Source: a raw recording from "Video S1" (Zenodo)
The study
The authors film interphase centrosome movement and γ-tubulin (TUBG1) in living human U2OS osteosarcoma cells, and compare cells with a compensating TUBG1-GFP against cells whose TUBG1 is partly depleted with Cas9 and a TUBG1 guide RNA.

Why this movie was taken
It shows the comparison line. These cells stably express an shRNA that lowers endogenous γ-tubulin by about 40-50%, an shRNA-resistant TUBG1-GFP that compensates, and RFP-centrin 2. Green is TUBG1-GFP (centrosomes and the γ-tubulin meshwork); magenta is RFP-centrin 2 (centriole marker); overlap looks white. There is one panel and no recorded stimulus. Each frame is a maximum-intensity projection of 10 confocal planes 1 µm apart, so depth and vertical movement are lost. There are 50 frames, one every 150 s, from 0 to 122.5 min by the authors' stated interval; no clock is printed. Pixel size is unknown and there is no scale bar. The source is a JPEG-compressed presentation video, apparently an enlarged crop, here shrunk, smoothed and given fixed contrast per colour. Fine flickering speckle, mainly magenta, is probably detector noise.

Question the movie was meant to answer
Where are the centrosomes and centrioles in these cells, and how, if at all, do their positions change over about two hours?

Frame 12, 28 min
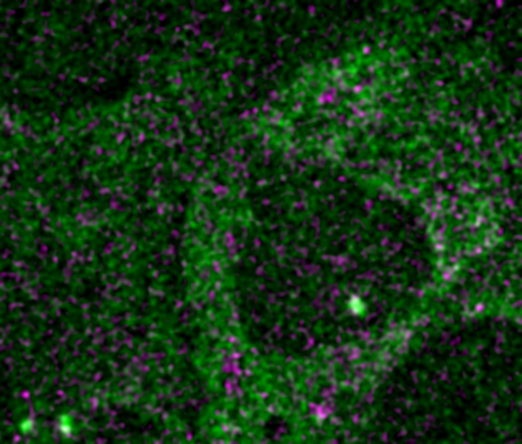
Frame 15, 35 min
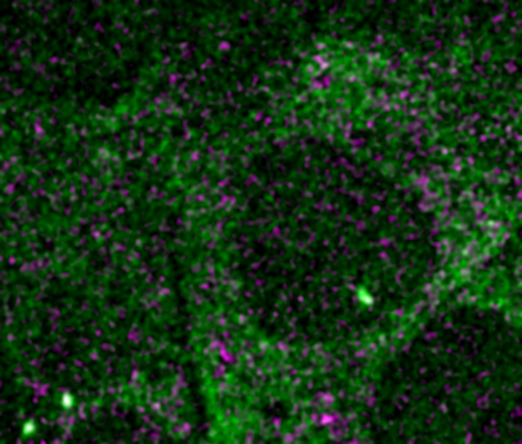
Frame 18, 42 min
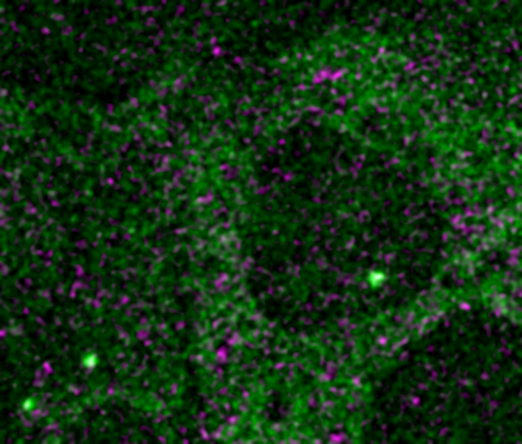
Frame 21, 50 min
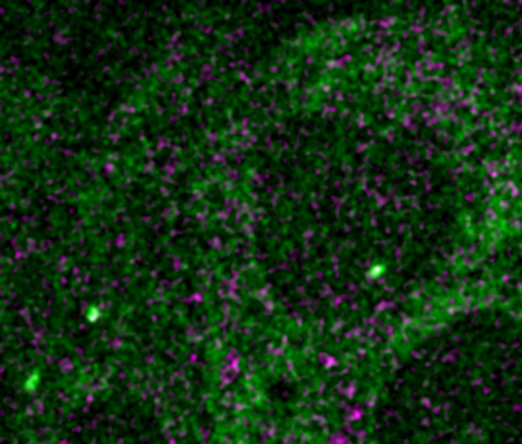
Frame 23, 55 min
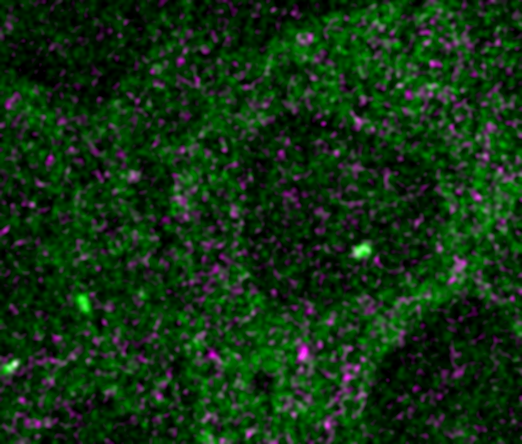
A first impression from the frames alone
One of two foci makes a round trip away from its nucleus and back, without a spindle. Seen in frames: two foci separate until about 62 min, mainly because the one nearer the main cell travels faster. It reaches more than half a nuclear width from its presumed nucleus, reverses, and is back against the nucleus by about 88 min. The partner keeps its course until it leaves view after 72 min, so drift cannot explain the reversal. Established knowledge: a loosened linker or a roaming daughter centriole can separate interphase foci, and U2OS centriole pairs can split transiently and rejoin (PMC5918241). Inference: the tether to the nucleus can be lost and regained within an hour, on one focus only. Full rejoining was not seen, and depth is lost.

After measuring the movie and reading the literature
Centrosome leaves nucleus and returns within an hour
In one filmed human cell, one of two centrosome spots moved away from the presumed nucleus by most of that nucleus's visible width, turned round and came back to move along with it, while its partner also moved farther off and then left the picture.

The tests that would show a nuclear tether lost and regained cannot be run here: there is no membrane, nuclear-envelope or linker marker, and height is lost. One part of the first reader's inference, that only one focus was affected, came out against it. What remains is one round trip, in one of three tracked foci, in one of two trackable cells in this movie.

The centrosome of an interphase cell usually sits close to the nucleus. At lower left a neighbour cell carries two TUBG1-GFP foci. A kymograph shows one of them making a triangular loop above the rising edge of its presumed nucleus, then riding that edge. Its gap to the nuclear outline is 21-25 px at the start, 123 px at 62.5 min, 12 px at 87.5 min, and 8-19 px for the next 30 min. The peak is about nine tenths of the visible nuclear width. Where an outline could be drawn, other settings gave 122-125 px at the peak and 11-15 px on return; some settings failed in single frames. The main cell's focus never read more than 16 px outside its nucleus.

Drift does not explain the loop: the focus moves 91 px down while the main centrosome moves 9 px up and the neighbour nucleus edge about 27 px up. Projection can only shorten distances, so it cannot invent the departure. It can fake closeness, so contact after the return is unproven. The movie is a cropped, compressed excerpt, and the nucleus and the partner are cut by its edge.

The partner's gap also grew, from 43-62 px to 80 px, before it left view. The two foci were never seen to rejoin.

The likeliest account is a split centrosome, or a duplicated pair, whose members move independently. The nearest paper opened, PMC5918241, reports transient splitting and rejoining in several human lines including U2OS. Unlinked RPE1 centrosomes move back and forth (PMC4441491), and arrested U2OS centrosomes cross cytoplasm to reach the nuclear envelope (PMC7262599). What is left as new is a single nucleus-relative round trip without drugs. The older account of roaming daughter centrioles was not openable and may cover it.

The source paper uses this movie to show that centrin follows TUBG1-GFP and plots movement range. Its text does not describe this trip, though Fig 4c, which I could not see, may draw the track. The other movie has no visible nucleus, so repetition is untested. The trip is seen; its cause, cell-cycle stage and mechanism are not tested.

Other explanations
1. G2 centrosome separation followed by congression. For: two separated foci moving unequally; reversible separation in U2OS under Eg5 block (PMC7262599). Against: no drug, a path off the nucleus, no nuclear breakdown within 60 min of peak separation. About 25%, as a state within the best explanation, not exclusive of it.
2. A and B belong to different cells, or A to the upper-left cell. For: at frame 26 A is about 155 px from the upper-left nucleus and about 120 px from the lower-left one; no membrane marker. Against: both start 30-40 px apart near one nucleus, A returns and follows it for 30 min, no boundary is seen on A's path although the gap to the main cell is visible. About 20%.
3. Drift or nuclear motion alone. Against: A and B move oppositely, and the nucleus supplies about a quarter of the closure. Under 3%.
4. Tracking swap or new particle. Against: one bright focus in every frame 9-50, continuous path. Under 3%.
5. Projection or outline error. The projection lowers distances and can hide a thin nuclear margin, so gaps could be off by tens of px, but the loop is in absolute coordinates and survives outline settings. About 5% for overturning the departure. Projection can, however, fake closeness on return, since height is lost.
6. Effect of the TUBG1-GFP/shRNA line or phototoxicity on cohesion. Untestable here; no parental movie.

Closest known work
Nearest: PMC5918241 (opened). Same: centriole pairs in Cal51, HeLa, RPE and U2OS split transiently and rejoin, often repeatedly (split is >1.5 um; about 10% of cells in most types). Differs: measures centriole-centriole distance and rootletin; no departure from and return to the nucleus in the passages read. Left as new: one tracked nucleus-relative round trip, n = 1.
PMC7262599 (opened). Same: U2OS, one centrosome moves farther, separation is reversible, centrosomes cross cytoplasm, pause at the nuclear envelope and continue. Differs: late G2/CDK1 arrest, return forced by Eg5 inhibition.
PMC4441491 (opened). Same: unlinked RPE1 centrosomes move back and forth; the authors propose the linker is temporarily lost and reforms. Differs: separations rarely above 3.5 um unless microtubules are depolymerised (10-12 um); no nuclear gap in the passages read.
PMC2850381 (opened). Same: centrosome-nucleus detachment in U2OS. Differs: needs dynein or BICD2 loss in G2/prophase; no return in the passages read.
PMC10488117 (opened; source). Same cells and movie; movement range only.
Piel et al. 2000 (roaming daughter centriole): not in the open collection. A lead from memory, and cited in PMC7262599 for asymmetric movement in early S phase; it may already cover this behaviour.

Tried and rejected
- The first automatic outline of the neighbour nucleus merged with cytoplasm in many frames; replaced by a seeded outline plus an independent edge fit, checked by kymograph and by varying settings.
- Claim that only A left the nucleus: rejected, B also moved away.
- My first statement that B started at 44-48 px left out frames 9-13 (49-62 px); corrected here.
- Centrioles per focus by elongation: inconclusive.
- Motility comparison with S3: rejected (unknown scale, no nucleus, foci swap rank).
- Conversion to micrometres: no scale. A typical 15-20 um U2OS nucleus would make the excursion roughly 13-18 um, as inference only.

